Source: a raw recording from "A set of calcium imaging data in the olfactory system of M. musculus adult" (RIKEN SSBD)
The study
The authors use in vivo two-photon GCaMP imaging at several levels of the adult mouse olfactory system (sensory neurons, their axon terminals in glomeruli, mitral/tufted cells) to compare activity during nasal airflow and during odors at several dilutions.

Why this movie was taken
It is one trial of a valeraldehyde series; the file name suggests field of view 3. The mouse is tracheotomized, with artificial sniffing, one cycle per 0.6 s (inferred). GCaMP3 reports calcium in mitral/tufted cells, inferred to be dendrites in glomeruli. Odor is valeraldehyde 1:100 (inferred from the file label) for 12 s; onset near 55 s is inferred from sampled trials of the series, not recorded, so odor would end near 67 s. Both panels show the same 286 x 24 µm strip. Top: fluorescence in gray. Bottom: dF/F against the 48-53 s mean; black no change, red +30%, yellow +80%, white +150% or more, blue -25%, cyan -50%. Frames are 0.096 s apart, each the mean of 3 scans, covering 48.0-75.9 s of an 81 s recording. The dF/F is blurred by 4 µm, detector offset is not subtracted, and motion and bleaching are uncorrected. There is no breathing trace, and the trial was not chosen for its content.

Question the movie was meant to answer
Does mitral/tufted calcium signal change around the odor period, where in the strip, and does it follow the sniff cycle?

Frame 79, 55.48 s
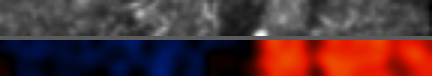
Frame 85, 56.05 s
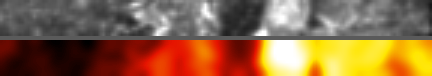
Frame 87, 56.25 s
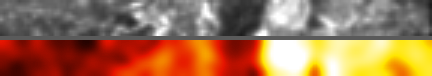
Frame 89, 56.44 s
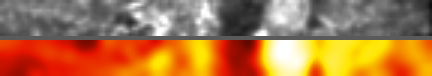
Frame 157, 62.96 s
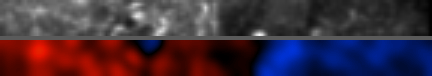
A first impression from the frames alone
The strongest and earliest odor responders shut down within about 3-4 s and sink below baseline, while weaker, later sites follow every sniff until about 67 s. Seen: the compartment reaches about +140% and the territory about +118% by 55.77 s. Both return to baseline by about 58.6 and 59.5 s, then sit at about -21% and -13% by 67 s. The bright neuropil (peak about +60%) and far end (about +33%) keep a 0.6 s rhythm through the inferred odor period. The order of response strength therefore reverses within a few sniffs, so the odor map a downstream reader receives at 56 s is nearly the opposite of the one at 63 s. Known: strongly driven sensory axons can adapt, and output of sensitive glomeruli can fall at high concentration. Inference: drive-dependent adaptation or depolarization block of sensory neurons, presynaptic inhibition, or local inhibition of the dendrites. A common bleaching or focus loss does not explain the sharp border at the dark gap, although part of the undershoot could be slow focus drift.

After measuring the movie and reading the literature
Strongest odor responders nearly shut off within seconds
In one field of a mouse olfactory bulb given a strong 12-second odor, the sites that answered first and hardest fell within 3-5 seconds to below their resting level and almost stopped following the artificial sniffs, while weaker, slightly later sites kept following them, in all four trials.

What is untested comes first: there is no dilution series, no input imaging, no drug block and no reference channel, so the cause is inference, and all counts come from one field in four trials.

What is seen holds in 4 of 4 trials. At odor onset the compartment and the territory beyond it brighten about 0.2-0.3 s before the left-side sites in 11 of 12 comparisons. In this trial they reach at least +143% and +120%, against +61% and +31% for neuropil and far end. Their sniff peaks shrink over several cycles, they cross baseline at 58.6 and 59.6 s, and their highest late sniff average lies below their lowest before odor (12 of 12 site-trials). Weaker sites keep a rhythm of 5-8% until about 67 s; the former leaders keep 0.2-1.6%. Early and late maps are nearly reversed (-0.84 to -0.93; -0.94 to -1.00 over six sites).

Some measurements pull the other way. Residual rhythm in the leaders is above its floor in three trials, so they are nearly, not fully, silent. The compartment had little rhythm to lose. The neuropil keeps its rhythm but only 6-25% of its mean, and the reversal is weaker in undivided fluorescence. Baseline division and offset therefore exaggerate the reversal, but cannot give opposite signs on the two sides. Texture and position are preserved, and the territory recovers within the trial, so drift or bleaching could add only a little.

The first reader also missed that the territory, in 4 of 4 trials, restarts at 68.3-68.8 s and follows every sniff at about five times its pre-odor amplitude to the end of the excerpt, while the compartment's mean stays low.

The simplest account is that strongly driven sensory neurons adapt or block, removing odor and airflow drive together, and that some recover as residual odor thins (about 55%). Bulbar inhibition and its release would look alike in output data (about 35%).

The source paper was not found, so whether its Figure 5 or S5 plots this is unknown. The nearest paper opened, a review, already derives the core pattern from isolated sensory neurons: sensitive ones signal onset and go silent, mildly driven ones continue. Lecoq et al. 2009 could not be opened and may cover more. What remains is a repeatable in vivo output case with undershoot and a sniff-locked restart. A dilution series in this field and axon-terminal imaging under GABA block would decide between the two accounts.

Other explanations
1. Inhibition within the bulb (presynaptic, intraglomerular or lateral): about 35%. For: undershoot; the rebound could be release from inhibition; non-monotonic mitral/tufted responses are tied to sensitive glomeruli. Against: neighbors under 100 um away keep following sniffs; the rebound lasts over 7 s; the compartment does not rebound. Needs GABA block and input imaging; not available.
2. Depolarization block of mitral/tufted cells: about 5%. Against: block would be expected to hold calcium up, not below baseline (inference).
3. Focus drift, bleaching or motion: about 3%. Against: texture preserved and shifts small, territory recovers within the trial, baseline similar in each trial. A small share of the undershoot is not excluded without a reference channel.
4. Odor supply running down: about 2%. Against: left-side rhythm persists to about 67 s in 4 of 4.
Processing: the strip is an excerpt (48.0-75.9 s, 24 um wide), averaged over 3 scans, blurred by 4 um. Blur mixes border pixels and probably explains part of the gap signal, but cannot make opposite signs across a wide gap. Dividing by baseline and the unsubtracted offset scale dF/F and exaggerate the reversal relative to raw fluorescence, but cannot change signs. Excerpting does hide when the rebound and undershoot end. No projection was used.

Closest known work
Nearest opened: PMC8369031, a review stating from in vitro data that mildly activated sensory neurons would encode a full pulse sequence while more sensitive ones signal its onset and then stay silent. Same pattern; left as new here are its appearance in bulb output in vivo, the undershoot, and the sniff-locked restart in one territory.
PMC6666444, Lecoq et al. 2009, peripheral adaptation codes for high odor concentration in glomeruli: not openable. PMC4585128 says it found fast, peripherally mediated adaptation of glomerular responses at high concentration in anesthetized rats. Probably the closest result of all; how much it already covers is unknown.
PMC4585128 (opened): after 30 s of odor glomerular responses fall, attributed to the periphery, and relative order is kept. Here the order reverses.
PMC4219419 (opened): with 15 s odor, tufted cells adapt fast to a weaker tonic state, no off responses in tufted cells; mitral cells are diverse. Here near-complete shutdown and one rebound.
PMC11908152 (opened): sensitive mitral/tufted glomeruli decline with rising concentration, said not to be rapid adaptation. Here the decline is in time at one concentration.
PMC4672005 (opened): mitral/tufted sniff responses change abruptly after the first sniff, as if concentration were lower.
PMC12236928 (opened): earliest glomeruli carry identity, later ones suppressed within a sniff; here, across sniffs, early responders lose out.

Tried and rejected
Phase was used to ask whether the rebound is odor-driven or airflow-driven. Territory minus neuropil phase goes from about 37-50 degrees before odor to about 122-126 degrees early in odor in the trials, an odor-related shift. Comparing pre-odor with rebound phase needs the sniff rate to better than about 0.003 Hz across 21 s; estimates range from 1.648 to 1.668 Hz, so this was dropped. Grey-panel dF/F gave larger values (peak +277%) because the display contrast is unknown, so color-decoded values are used. A first motion run failed on a function argument and was repeated. A check's print was cut within trial 19; the rebound start (68.33 s) was measured in a check. My first version called the leading sites silent; a check narrows that to nearly silent, since residual rhythm is above its floor in three trials.

